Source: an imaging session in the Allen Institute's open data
# Inhibitory neurons in visual cortex keep reporting a picture that has stopped changing

Visual cortex is usually described as a detector of change, and its inhibitory neurons as cells that care little about the details of an image. In this session a novice mouse faced motionless stripes for about ten seconds at a time. Its inhibitory neurons did greet each new pattern with a brief, broadly tuned burst. But afterwards they settled into a state specific to the pattern on the screen, and stayed there.

Three quarters of them even distinguished two gratings of the same orientation, one being the other turned upside down. The strongest preference belonged to a group of large cells centred about 240 µm below the surface. These visual signals rode on a much bigger one, which followed the mouse's fidgeting and licking and swept up nearly every cell.

## The circuit and the experiment

Inhibitory neurons are a minority in primary visual cortex, but they control when and how strongly the excitatory majority fires. Other work has established a division of labour among them. Parvalbumin (PV) cells inhibit cell bodies, somatostatin (SST) cells inhibit dendrites, VIP cells mainly inhibit other inhibitory cells, and neurogliaform cells spread slow inhibition near the surface. This mouse, a male about four months old, made the calcium indicator jGCaMP8s in inhibitory neurons of all classes. Any class assigned to a cell below is therefore a guess.

Eight stacked planes, each 400 µm square, were imaged 9.5 times a second for an hour. They lay 35 to 316 µm deep, from layer 1 to roughly the top of layer 4. The results concern 370 cells with stable signals out of 581 candidates, after setting aside dendrites, drifting cells, cells at the image edge and likely duplicates between planes. Activity is given as percent change in fluorescence (ΔF/F), or in units of a cell's own standard deviation (SD).

The mouse was at the first stage of learning to lick for water when an image changes. A static grating stayed on the screen without gaps and turned by a right angle 266 times, remaining for a median of 10.5 seconds. There were four gratings, at 0°, 90°, 180° and 270°. By convention I call them vertical A, horizontal A, vertical B and horizontal B, and call the two of each orientation twins. Twins presumably differ only in where their light and dark bars fall, although the images were not available to confirm this.

The mouse had barely learned the rule. It cut short 555 of 855 trials by licking early, which postponed the next change. Leaving aside 15 changes that came with free water, it licked in time after 64 of 251 (25%); these are hits, and the rest misses. Its ongoing licking habits predict about 17% by chance, which suggests some real detection. However, it licked nearly as often after sham changes, 7 of 34 (21%).

## 1. Most cells tell twin gratings apart

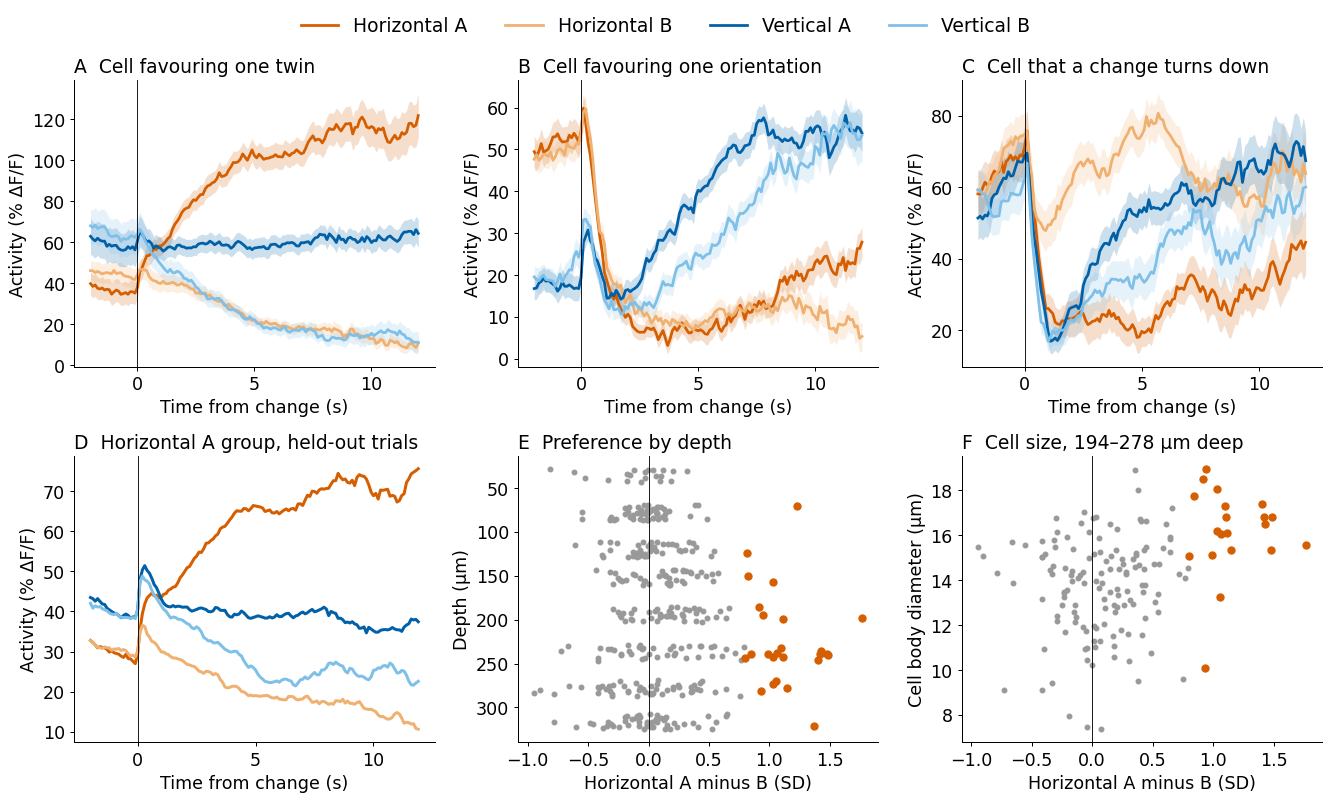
Between 4 and 15 seconds after a grating appeared, 261 cells (71%) distinguished vertical from horizontal, allowing for the mouse's movements. Just as many, 276 (75%), distinguished at least one pair of twins. Many of these differences were small, but some were dramatic. The cell in panel A climbed steadily under horizontal A and sank under horizontal B. The cell in panel B behaved more conventionally, treating twins much alike and favouring vertical.

Preferences were stable: across cells, twin preferences in the two halves of the session correlated at about 0.85. The population's activity five to six seconds after a change identified which twin was showing on 96% of held-out trials, where chance is 50%.

The measured behaviour does not explain this. Wheel movement, licking and reward together identified the twin on only 58% of trials, while the cells reached 95% on trials in which the mouse sat still. Nor does the glow of surrounding axons and dendrites explain it, since the count of selective cells was 275 with that background left in and 286 with it removed as fully as possible.

The likely source is the layout of receptive fields. Many excitatory cells in visual cortex have separate regions that prefer light and dark, so shifting the bars changes their drive. An inhibitory cell that pooled all its neighbours evenly would average away much of that sensitivity. These cells may keep some of it, which would fit the finding that PV cells connect most strongly with excitatory cells whose responses resemble their own (Znamenskiy and colleagues, Neuron, 2024). More simply, they could be reporting how bright their part of the screen is, and these four gratings cannot separate the two ideas.

## 2. A group of large cells favours one grating

Preferences did not cancel out across the population. At 194 and 238 µm, 52 of 100 cells favoured horizontal A over its twin and only 16 favoured B. In the top three planes the split was even, 19 against 19.

Twenty-five cells favoured horizontal A by more than 0.8 SD, whereas only three favoured B that strongly (panel E). Twenty of the 25 lay between 194 and 278 µm, and 12 in the plane at 238 µm. Their cell bodies were larger than those of other cells at these depths, with a median diameter of 16.3 against 14.1 µm, although most large cells there did not belong to the group (panel F). The link between size and preference held after allowing for brightness.

Cells picked in this way on half the trials behaved the same on the other half (panel D). Nine to ten seconds into a grating they stood at 72% ΔF/F for horizontal A, 36% and 24% for the two verticals, and 16% for horizontal B. Their best and worst stimuli thus had the same orientation. They also fluctuated together beyond what stimulus and movement explained, with a median pairwise correlation of 0.42, against 0.19 among other cells at those depths; their cleaner signals account for a little of that gap. They look like the strong end of a continuum rather than a sharply separate class.

A plausible cause is that this small patch of cortex sees only a small part of the screen. In the published protocol, one light and one dark bar together span 25° (Garrett and colleagues, eLife, 2020). One twin could therefore park a dark bar or an edge over the whole patch, and the other its opposite. Cells that sum local activity would inherit that bias, and their size and depth make PV basket cells my first guess. Within the patch, a cell's position said little about its preference. The group was scattered over some 300 µm, and cells within 60 µm of each other shared no preference beyond that of their plane (correlation −0.03).

## 3. The report persists, but its slow growth may be only calcium

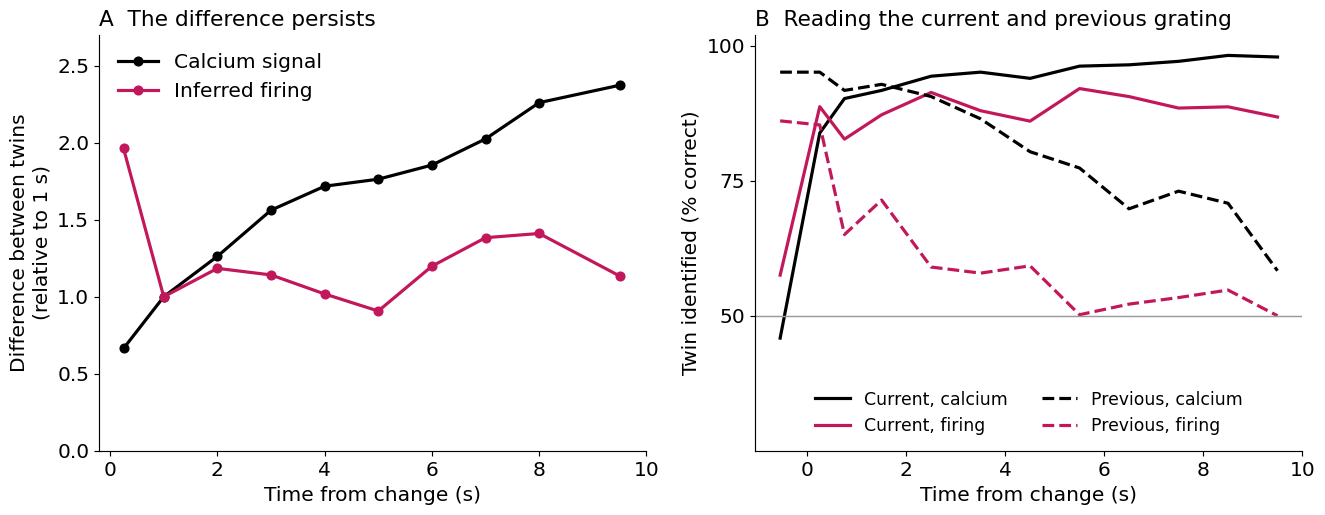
Adaptation should erode the response to an unchanging image. Yet across the 144 gratings that lasted more than ten seconds, the difference between twins in the calcium signal grew 2.4-fold between one and ten seconds (panel A). In the large cells it took about 2.5 seconds to reach half its final size. Twins were identified on 84% of trials in the first 0.4 seconds and on 98% in the tenth second (panel B).

It is tempting to conclude that inhibition sharpens with time, and there is a partial precedent. During ten seconds of a high-contrast drifting grating, PV and VIP cells mostly grow more responsive, with time constants of 6 to 8 seconds (Heintz and colleagues, Nature Communications, 2022). The large cells here were also capable of speed: when the mouse began to move, their signal completed most of its rise in 0.8 seconds.

But calcium accumulates in a steadily firing cell, and firing inferred from the same traces tells a plainer story. Its twin difference was greatest at onset, halved within a second, and then held roughly level, ending at 1.1 times its one-second value. It still identified the twin on 87% of trials in the tenth second. Inferred firing is itself uncertain in busy inhibitory cells, so the safe conclusion is that selective activity persists. Growth in firing is unproven.

The same caution applies to an apparent memory. Four to five seconds after a grating had gone, calcium still revealed which twin it had been on 80% of trials. Inferred firing managed only 59%, so most of that trace is probably lingering calcium.

What keeps the input alive is unknown. Sustained firing in the retina and thalamus could do it, and so could small eye movements that repeatedly nudge the bars across receptive fields.

## 4. A change triggers a brief burst, strongest at depth

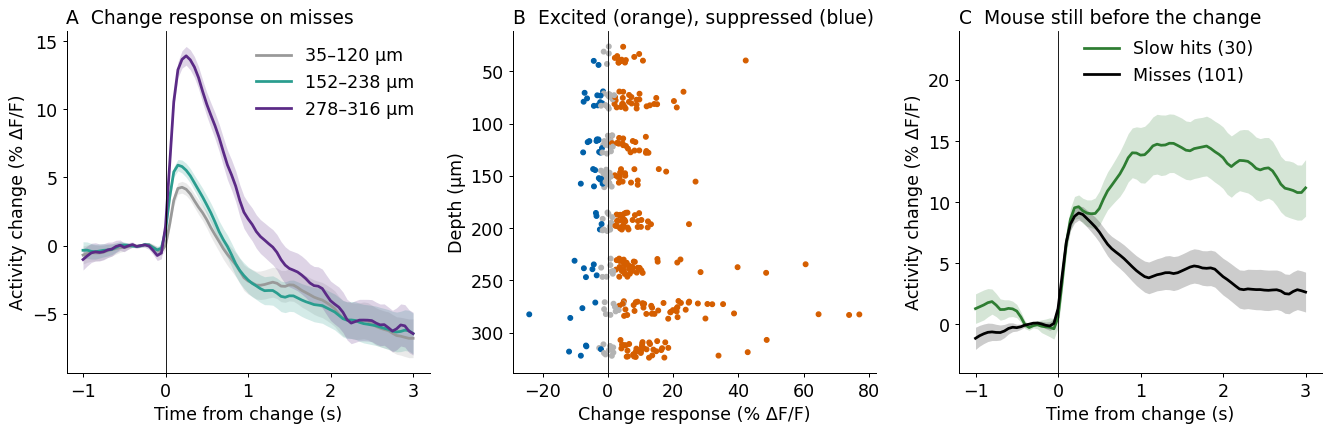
The first response to a change was fast and widely shared. It began within a tenth of a second, peaked at about 0.2 seconds and had halved by 0.5 to 0.8 seconds (panel A). Compared with lick-free moments without a change, 233 cells (63%) were excited, or just under half with the background glow removed in full. Of the 233, 89% rose on average for all four gratings. They were not blind to the pattern, though: a typical excited cell rose by 11% ΔF/F for its best grating and 7% for its worst.

The burst averaged 3.4% ΔF/F at 35–120 µm, 5.0% at 152–238 µm and 12.2% at 278–316 µm. The share of excited cells rose from 52% to 63% to 75%. The gradient was not smooth: the weakest planes were at 120 and 152 µm, and the strongest at 278 µm (panel B). It remained when the mouse was motionless and when each cell was scaled by its own variability. The surrounding axons and dendrites also responded most at depth, but the cells' gradient survived removal of that glow.

This fits feedforward inhibition, although the mix of cell classes also changes with depth. Thalamic input arrives most densely in layer 4 and is known to recruit fast inhibition there and just above. A turning grating switches light to dark, or dark to light, over much of the screen, so any change would excite many inputs at once.

Roughly a tenth of the cells, fifty at most, dipped instead. The count is uncertain, because few fell this early before the brightening background was subtracted. Some dips were deep and took seconds to recover, as in panel C of the first figure. A slower fall was more widespread. Two to three seconds after a change, the population lay about 6% ΔF/F below its earlier level, allowing for movement, and sham changes caused no such fall. Inhibition from the cells that burst could explain the dips, as could the loss of drive from the previous grating. VIP cells are candidates for the targets, since high-contrast drifting gratings are known to suppress them (Millman and colleagues, eLife, 2020).

## 5. The cortex registers the changes that the mouse misses

The burst was reliable enough to reveal a change on 186 of 187 misses and on all 64 hits, with false detections at 1.5% of comparison moments. The mouse's poor performance was not caused by a failure of the signal to reach visual cortex.

At first sight the burst was bigger on hits, 9.9% against 6.8% ΔF/F. But hits tended to follow stillness, and quick licks added activity of their own. Among trials that began with a still mouse, hits with licks later than 0.6 seconds had the same burst as misses, 8.6% against 8.3% (panel C). The two diverged only about half a second after the change, as the mouse began to act.

Unrewarded bouts of licking raised average activity as much as rewarded ones, about 10% in each case, so this late rise needs no special reward signal. Beneath that average, about half the cells did respond differently to the two, some more and some less. Rewarded bouts lasted longer and followed a visual change, so the water itself need not be the cause.

The mouse's state predicted its success. It caught 33% of changes that arrived while it was still and 14% of those that arrived while it was moving. The bottleneck at this stage of learning probably lies downstream, in linking an available visual signal to a lick, or in the motivation to do so.

## 6. Fidgeting recruits almost every cell

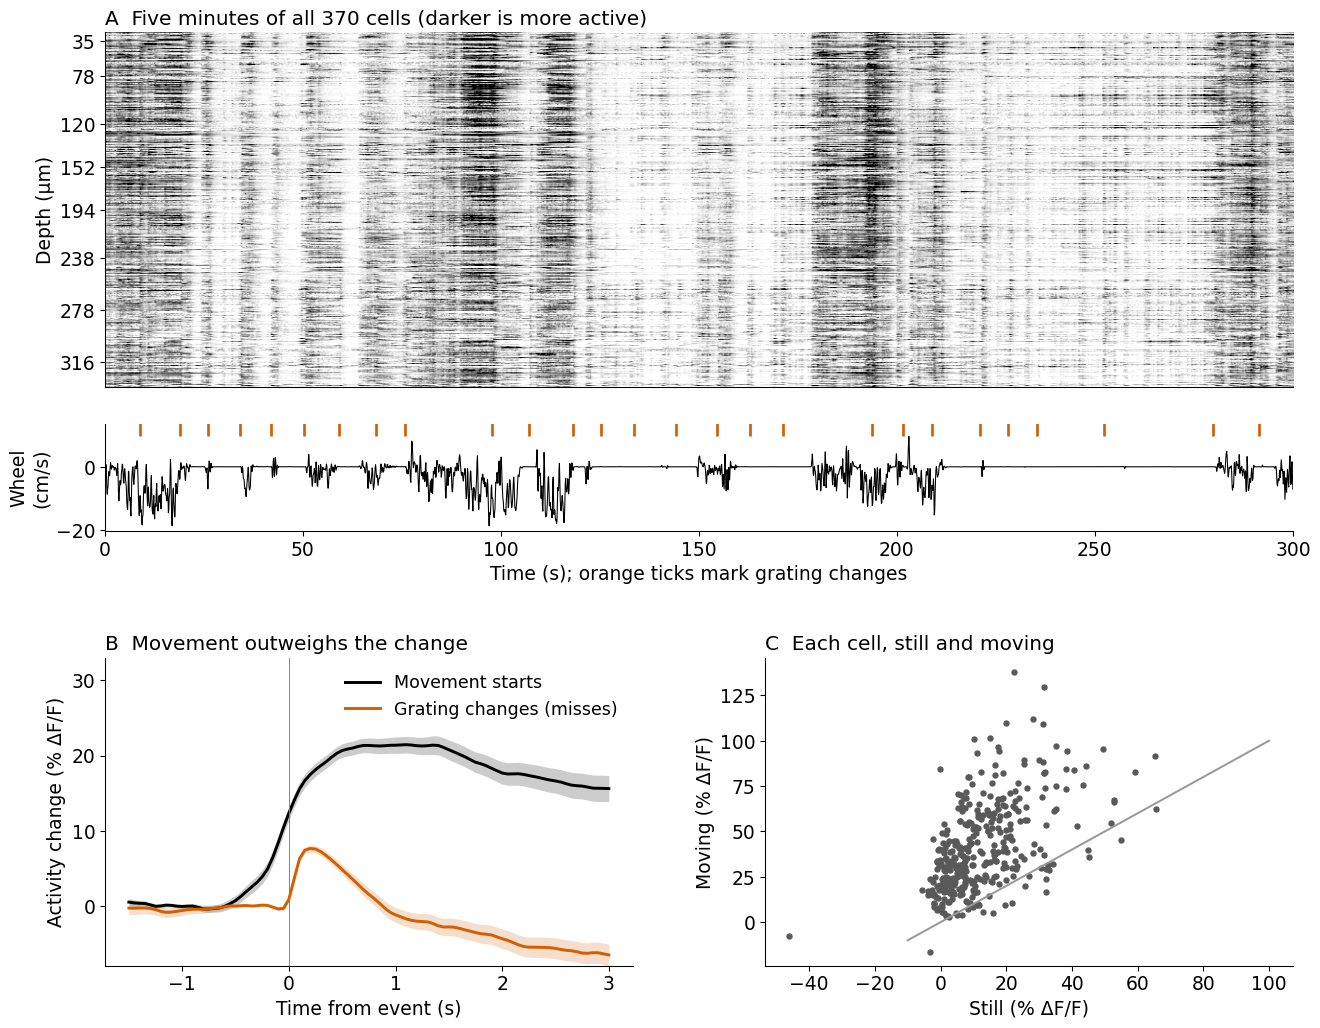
This mouse hardly ran. It moved forward faster than 5 cm/s for only 47 seconds of the hour. Yet the wheel was in motion about 60% of the time, mostly rocking or being pushed backward, and the inhibitory population followed these movements closely (panel A).

Activity rose with movement in 336 cells (91%) and fell in only nine; about four fifths still rose with the background glow removed in full. It averaged 12% ΔF/F during sustained stillness, 31% during small fidgets, 52% during backward pushing and 58% during the rare forward runs. Vigour mattered much more than direction. Individual cells varied widely: moving added 4% at the tenth percentile, 25% at the median and 54% at the ninetieth (panel C).

At 99 movement onsets well separated from grating changes, the population rose by 21% ΔF/F, nearly three times its peak response to a missed change (panel B). Most onsets included licking, but the 14 without licks gave a similar rise. Activity began to climb about 0.4 seconds before the wheel clearly moved, though only about 0.15 seconds before its first twitch. A rise lasting seconds, in most cells at every depth, argues against simple displacement of the tissue, which should dim many cells.

Movement, licking and reward predicted 27% of the median cell's variance in held-out data, and the gratings 7%. Behaviour was the better predictor in 85% of cells. The large cells that favoured horizontal A were unusual in weighting the two equally, at 26% and 24%.

Movement strengthened the lasting pattern but not the burst. The change burst was similar in stillness and movement, 7.0% and 6.1% ΔF/F, once background trends were allowed for. Twin differences, however, were about 1.5 times larger during movement. This held at matched times after a change, between still and moving spells under the same grating, and in inferred firing. The cells may become more sensitive to their input, although the indicator could also exaggerate differences in already active cells.

A well-known model holds that running activates VIP cells, which silence SST cells. That would leave a sizeable suppressed population, which was not seen in this fidgeting mouse. The result agrees better with reports that PV, SST and VIP cells all increase their activity with locomotion during visual stimulation (Pakan and colleagues, eLife, 2016). Here, small movements were enough. Arousal-related acetylcholine and motor-related input are probable causes. Without a pupil record, they cannot be separated from each other or from eye movements that refresh the image.

## 7. Activity is dense and slow

Excitatory cells in these layers are known for rare, isolated calcium events. These inhibitory cells instead drifted between sustained levels. Averaged over half a second, the median cell was clearly above its baseline, by four times its noise, for 46% of the session. Fewer than one cell in ten was active for less than a tenth of the time. At a given moment, 26% of cells were active in stillness and 60% during movement. The busiest tenth of a typical cell's hour held only a quarter of its total signal.

Much of this activity was shared. A single common fluctuation carried 35% of the population's variance, and the median pair of cells correlated at 0.31. Fluctuations lasted about 7 seconds in the upper six planes and 3.5 seconds in the deepest two, measured as the time over which a cell's signal loses most of its resemblance to itself. Continuous firing, smoothed by calcium handling, probably produces this appearance. The faster deep signals could reflect stronger sensory drive, a different mix of cell classes, or both.

## What the session suggests

In this one mouse, inhibitory activity had three components: a common level that followed movement, a brief burst that marked each change, and a lasting pattern that specified what was on the screen and was stronger when the mouse moved. The third is easily missed when images are flashed briefly or when twin gratings are averaged together.

My guess is that the lasting pattern mirrors local excitation and keeps it in check for as long as a scene stays in view. Excitatory cells were not recorded, so that remains untested. The idea predicts that sliding the grating by half a cycle should reverse the large cells' preference, and that their favourite grating should differ in a patch of cortex viewing the neighbouring bar.

